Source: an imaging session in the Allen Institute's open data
# Inhibitory cells in higher visual cortex mark the restarts of a running mouse

This mouse hardly sat down. In 63 minutes she covered about a kilometre of wheel, running 84% of the time at a typical 37 cm/s. About seven times a minute she checked her stride, stood for about a third of a second and set off again. Those hundreds of small interruptions exposed a division in her visual cortex that a comparison of running with resting would largely hide.

In primary visual cortex (V1), the parvalbumin (PV) inhibitory cells followed locomotion: they dimmed when she stopped and recovered as she ran. In three higher visual areas, the same class of cell brightened at these interruptions, in two of them chiefly as she got going again. These cells were most active when her gait was halting, and fell below their average during fast running. Many PV cells were also biased toward one direction of visual motion, a few of them strongly.

## The cells and the experiment

PV cells are fast-firing interneurons that inhibit the cell bodies of nearby excitatory neurons. Other work shows that they collect input from many neighbours and are usually broadly tuned (Mesik and colleagues, 2015). They are therefore thought to report overall local activity and hold it in check. In V1, running raises their activity, even in darkness (Pakan and colleagues, 2016).

Here, PV cells of a six-month-old female carried the calcium indicator GCaMP6s. Four areas were imaged together, each at two depths between about 150 and 300 µm, about 11 times a second. There were 67 cell bodies bright enough to measure: 20 in V1, 17 in the anterolateral area (AL), 16 in the anteromedial area (AM) and 14 in the posteromedial area (PM). The last three belong to the mouse's putative dorsal stream, which is associated with motion and action.

With no task recorded, the mouse watched 1,989 one-second displays of bright moving dots, half a second apart. The dots filled the screen, filled a round patch, or formed a patch moving against a background. Patch size, dot speed, density and coherence (the share of dots moving together) varied. Twelve minutes of flickering sparse noise ended the session. Motion is called forward (toward the nose), backward or upward, assuming the institute's usual convention. The display was not coupled to the wheel.

Activity is given as a percentage of each cell's average brightness, and ± and error bars show standard errors. A faint leak of screen light was subtracted along with the glow of surrounding tissue. Brightness drifted over the hour, probably with focus, more than twofold in a fifth of the cells. All measurements come from one session, with one small region per area.

## A brief pause sends V1 and the higher areas in opposite directions

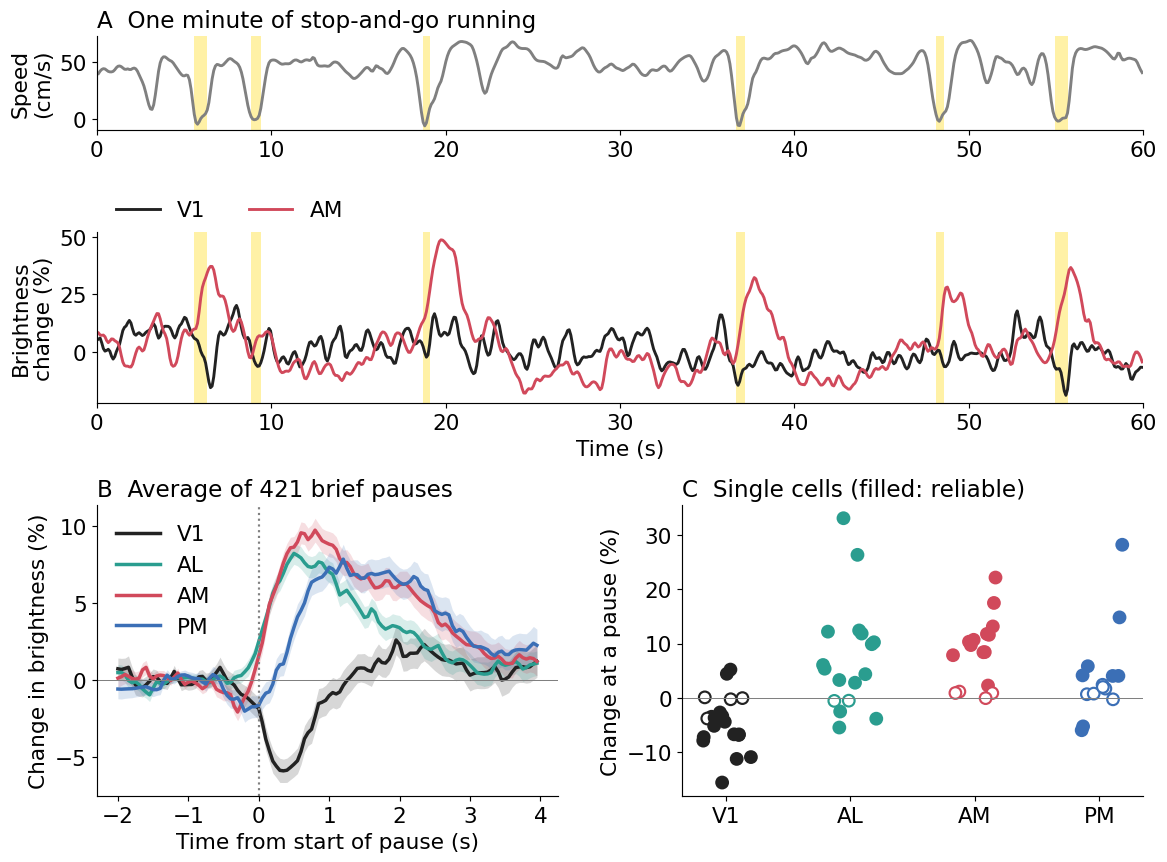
The mouse made 421 brief pauses in mid-run, dropping below 5 cm/s for a median of 0.37 s (yellow bands in panel A, a particularly clear stretch). In the second after a pause began, V1 cells dimmed by 4.5% on average. Cells brightened by 7.4% in AL, 8.5% in AM and 4.1% in PM, with standard errors of about 0.7 throughout. Measured against randomly shifted pause times, 14 of the 20 V1 cells reliably dimmed and two brightened. In the higher areas, 30 of 47 brightened and five dimmed, and their average rose at three pauses in four.

A few cells responded far more than the rest. Two in AL gained 33% and 26%, and one in PM gained 28%, against a higher-area median of 4%. Depth mattered only in AL, where the deeper cells gained 12% and the upper ones 1%.

The split did not depend on what was on the screen. AM gained 8.5% during both dots and sparse noise, and individual cells responded similarly under the two (correlation 0.77). It was present in both halves of the session, in pauses without blinks, and whether the pupil widened or narrowed. Rapid eye movements, which accompanied about 70% of pauses, did matter. Without one, V1 dipped as usual, but AM gained only 5%, AL 3% and PM nothing.

Braking could also jolt cells out of focus, and this may contribute. Cells that drifted brighter over the hour tended to have more positive pause responses (rank correlation 0.29, and 0.56 within V1). But V1 fell and the higher areas rose among cells drifting either way. The surrounding mesh of PV fibres, which should be less sensitive to focus, showed the same higher-area rise, although its V1 dip was small. The rise also outlasted the pause by seconds, as a calcium signal would. The likeliest reading is that V1 briefly loses a sustained drive from locomotion while the higher areas receive an additional, transient input.

## In AM and PM, the extra activity belongs mostly to setting off

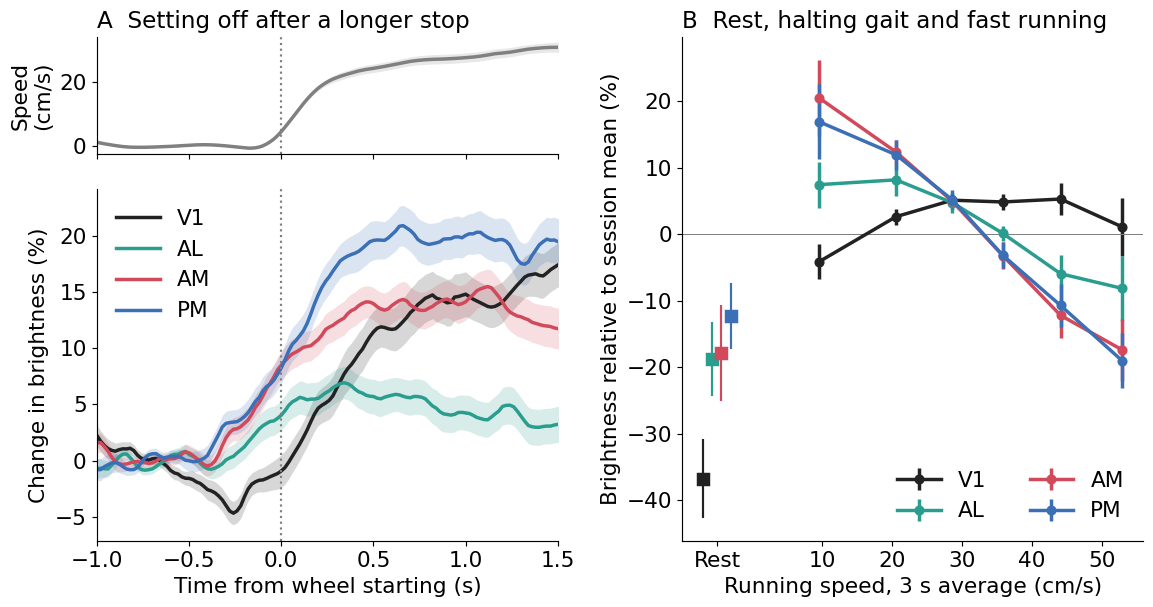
In a brief pause, stopping and starting are too close to tell apart. Longer stops separate them. On 36 occasions when the mouse halted cleanly and stayed still, every area had dimmed a little over a second later: V1 by 29% and the others by 7–10%. Standing still does not excite these cells, although five cells in AL and three in AM brightened briefly at the halt itself. The AL cell that gained 26% at pauses rose 20% at stops and dimmed at departures, so part of AL's pause response belongs to braking.

Starting excited every area. Across 97 departures from stops of roughly one to six seconds, AM and PM cells were already up by about 5% in the last fifth of a second before the wheel got under way, while V1 remained 2% down (panel A). AL reached half of its rise 0.14 s before the wheel passed 5 cm/s, AM 0.04 s before, PM 0.06 s after and V1 0.32 s after. AM thus led V1 by 0.36 s (95% interval 0.24–0.48 s), partly because V1 was still fading from the stop. After 29 stops longer than 2.5 s, the lead was about 0.2 s, and V1 too rose ahead of the wheel, by 7% against 9–13% elsewhere. The early rise is therefore common to all four areas. The higher areas differ in overshooting their running level after a brief pause, whereas V1 does little more than regain it.

Rapid eye movements clustered about a quarter of a second before departure. With such a movement, AM had gained 10% by the time the wheel started. Without one it had gained 6%, and the early rise shrank to a third in PM and nearly vanished in AL, although all caught up within a second. During steady running, an eye movement alone was followed by a rise of only 2–3% in AM and PM. Setting off seems to be a combined act of eyes and body, and the cells reflect both parts.

A plausible source is a copy of the movement command, arriving from frontal or retrosplenial cortex or from higher-order thalamus. That is a guess: the mouse may shift her posture, and see or feel herself doing so, before the wheel moves. The cells predicted a stop 0.6–1.1 s ahead hardly better than chance (0.53, where 0.5 is chance and 1 is perfect).

## Higher-area PV cells are busiest when the gait is halting

Over longer stretches the areas had quite different relations to speed (panel B above). V1 behaved like a switch. Its cells were 37% below their session average during prolonged rest, 4% below during halting progress at 3–15 cm/s, and 5% above when the mouse exceeded 40 cm/s. AM cells went from 18% below at rest to 20% above during halting progress, then back to 13% below at speed. PM ran a similar course (−12%, +17%, −12%), and AL a shallower one. Allowing for slow drift preserved this shape, but left AM only 9% and PM 5% below average at speed, still above rest. The halting state was the most active of the three for 35 of 47 higher-area cells, but for only 4 of 20 V1 cells.

While the mouse was on the move, AM activity correlated with speed at −0.54, and at −0.52 with pupil size and time in the session accounted for. The pattern held separately in early dots, late dots and sparse noise. The resting values are the least certain, because prolonged rest totalled only four minutes.

A large survey has already found that running often goes with lower activity in AM and PM, unlike in V1 (Christensen and Pillow, 2022). This session suggests one contributor. Halting progress contained about 33 starts a minute and fast running almost none, so a cell that fires at each start will appear to prefer low speeds. That cannot be the whole explanation, since AM still correlated with speed at −0.38 well away from any stop. The result also argues against the idea that rising PV inhibition quiets these areas at speed. The PV cells themselves were turned down, perhaps because their excitatory input fell.

## Many PV cells prefer one direction of motion

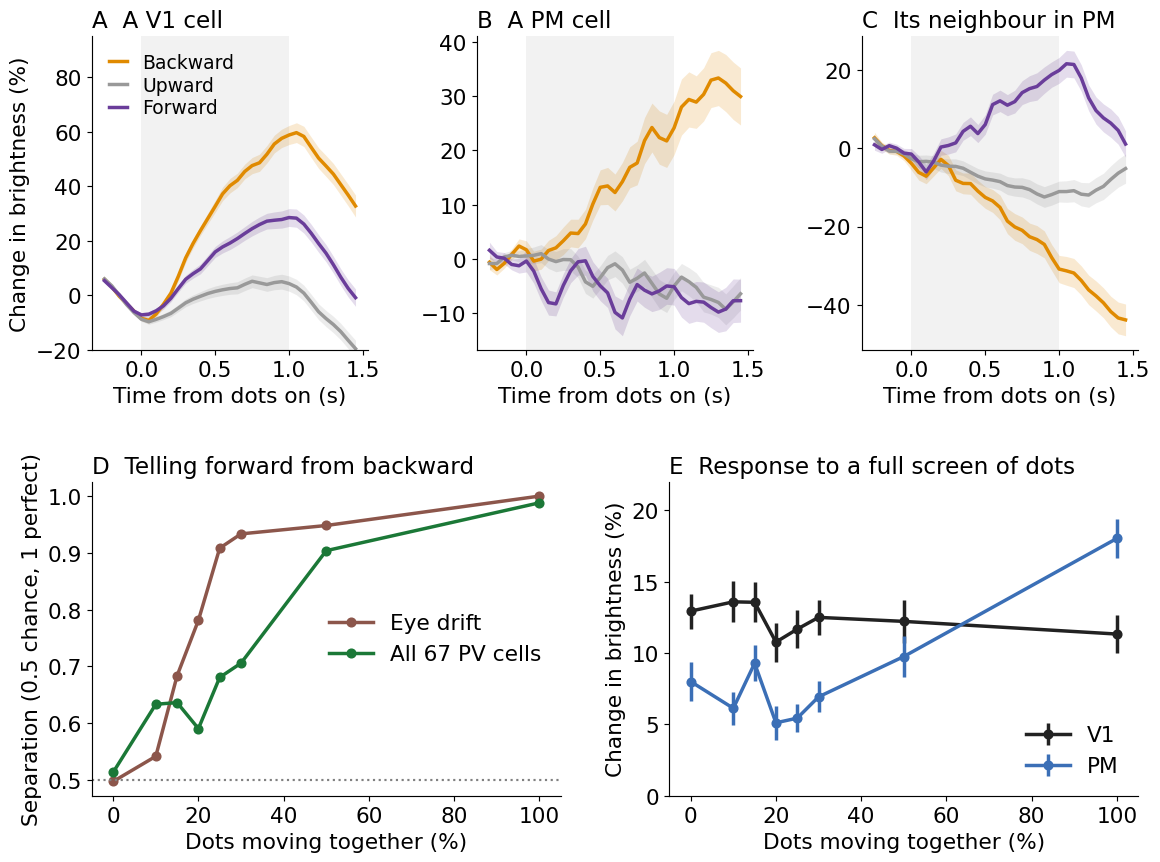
Of the 67 cells, 29 (43%) responded differently to forward and backward motion of a coherent full screen of dots (with or without a small patch), after allowing for running and pupil size. They included 10 of 20 in V1, 8 of 16 in AM and 9 of 14 in PM, but only 2 of 17 in AL. Twenty preferred forward motion and nine backward. Preferences in the earlier blocks of trials matched those in the later ones (correlation 0.86).

Most were modest biases, typically 14 percentage points or half the trial-to-trial scatter, but a few cells were striking. One V1 cell gained 50% for backward motion, 24% for forward and just 3% for upward (panel A). Two PM cells about 100 µm apart behaved as opponents (panels B and C). One rose 21% for backward motion and fell 7% for forward. The other fell 24% for backward and rose 16% for forward. Among pairs of selective cells in the same field of view, 43% had opposite preferences, as random mixing would give, so no single shared signal such as arousal accounts for the tuning.

If each PV cell averaged all its neighbours indiscriminately, nearby PV cells should agree. These cells probably draw on a biased sample of their excitatory neighbours. Inhibition between PV cells, which is well established elsewhere, could sharpen such biases into opposition, although nothing here shows that the two PM cells were connected.

## PM responds to coherence, V1 to the dots themselves

V1 cells responded about equally to dots moving at random and dots moving together, gaining 13% and 11% (panel E). PM cells more than doubled their response, from 8% to 18%, mostly at the highest coherence. AM gained from coherence chiefly when the motion was forward. Stronger responses to coherent motion in PM and AM than in V1 are known from excitatory populations (Sit and Goard, 2020), so the PV cells may inherit this difference from the local circuit. That study also found coherence sensitivity in AL, which responded weakly here, and a dependence on position in the visual field, which could differ between these four regions.

One result complicates the picture. PM's 18% response came in the opening block, when only one trial in eight was fully coherent. Later, when all were, the same dots raised PM by about 4%, while V1 still gained 9%. PM may respond especially to coherent motion that is rare, but lingering signal from preceding trials and the passage of time could also explain the decline. Faster dots still drove it well: the fastest raised PM by 15% and V1 by 17%, the slowest by 3% and 5%.

In the opening block, the cells together identified forward versus backward motion on 94% of held-out trials at full coherence, 77% at half coherence and about 60% at 25–30% coherence. Over all fully coherent trials in the session they scored about 86%, and PM's 14 cells alone about 80%. Yet the mouse's reflexive following eye movements did better, giving the direction on 79% of trials at only 25% coherence (panel D shows how well each signal separates the two directions). Trial-to-trial fluctuations in the eye and in the cells were unrelated (correlation −0.02). The cells were thus unlikely to be simply echoing the reflex, which is known to rely largely on subcortical pathways.

## A large patch drives PV cells better than a full screen

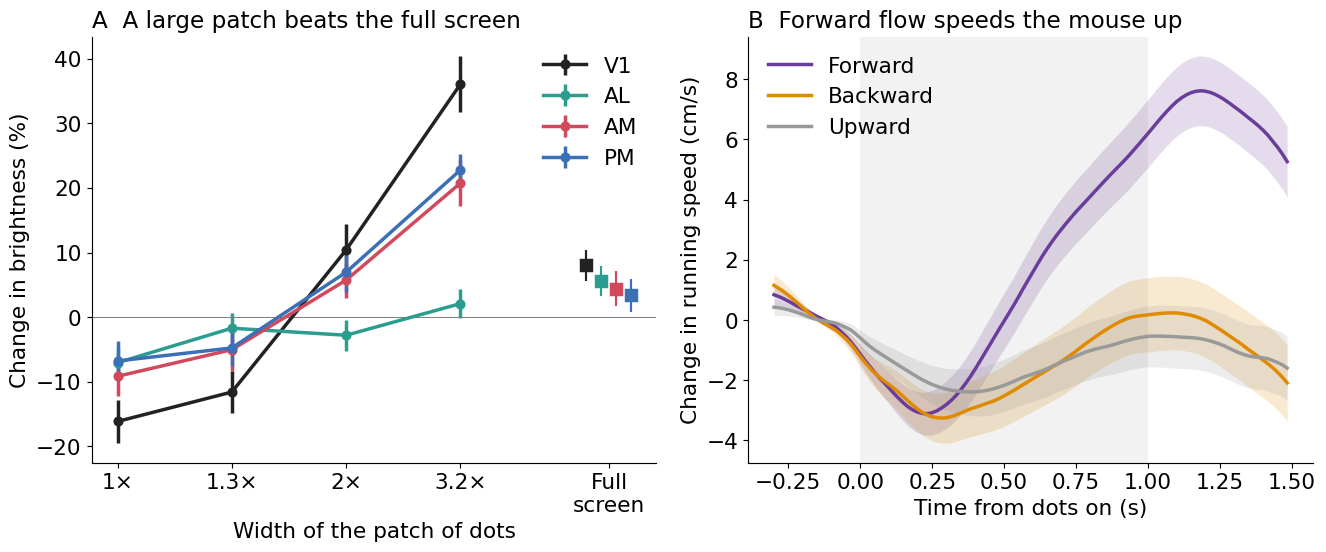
More dots did not always mean more PV activity. The largest patch, shown alone, raised V1 cells by 36%, AM by 21% and PM by 23% (panel A). A full screen of horizontal motion in the same block raised them by only 8%, 4% and 3%. Eighteen of the 20 V1 cells favoured the patch, while AL showed no such preference. The smallest patches gave negative values, probably because they did too little to offset the fading response to the previous trial.

A background moving in a different direction halved V1's response to the large patch, to 18%. Conversely, a small patch moving opposite to the background added 6.3 ± 1.3 percentage points to V1's response to uniform motion. It added only 2–3 points in AM and PM and nothing in AL. The V1 effect disappeared at half coherence or less (0.6 ± 1.0) and when patch and background moved at right angles (1.3 ± 1.6), which suggests that it needs clearly opposed motion.

This resembles surround suppression, in which broad, uniform stimulation weakens cortical responses. PV cells here were subject to that suppression, so they are unlikely to be its source. Somatostatin interneurons, which are known to sum over large regions, are a candidate. Two cautions apply. Receptive fields could not be mapped, so the patch edge may have been the effective stimulus. A full screen was also much brighter, narrowed the pupil and drew the eyes along, changing what reached the retina.

## Forward flow keeps the mouse running

The dots changed the very behaviour that the cells were tracking. Coherent forward motion raised running speed by 5.7 ± 1.0 cm/s within about a second, whereas backward and upward motion changed it by less than 1 cm/s (panel B above). Forward flow also made stops rarer. When already running, the mouse halted on 10 of 164 forward trials (6%), against 90 of 438 trials with other directions (21%). That gap appeared only after the opening block, during which she seldom stopped under any full screen.

A world sliding forward is what an animal sees when it slips backward, so this may be a stabilising reflex, or an attempt to turn with the dots. Nothing here shows that cortex produces it. It does mean that a supposedly passive stimulus can reach these PV cells by two routes, through vision and through the movements it provokes.

## Continuous activity, shared across the higher areas

These cells were not sparse. The typical cell's busiest tenth of the session held only 19% of its signal above its own floor, and no cell exceeded 28%. Noise alone would spread as evenly, but the cells also had activity to lose: 57 of 67 were dimmer at rest than during running. Large surges came fewer than twice a minute and lasted about 2.5 s. They are presumably swells in ongoing rapid firing, since the indicator cannot resolve single spikes in such cells.

Those fluctuations divided the areas much as the pauses did. During running, with average stimulus responses set aside, the three higher areas correlated with one another at 0.51–0.66, but with V1 at only 0.17–0.37. A cell in AM was almost as closely tied to a cell in PM (0.18) as to another in AM (0.22), and half as closely to one in V1 (0.09). Running, eye movements and pupil size accounted for only about 40% of what the higher areas shared. The rest may reflect other common inputs or connections among the areas.

In this mouse, then, higher-area PV cells combined individual visual preferences with a widely shared signal about starting to move. Whether that burst of inhibition damps the visual disturbance of setting off, or merely balances a burst of excitation, would take a recording of the excitatory cells beside them to decide.

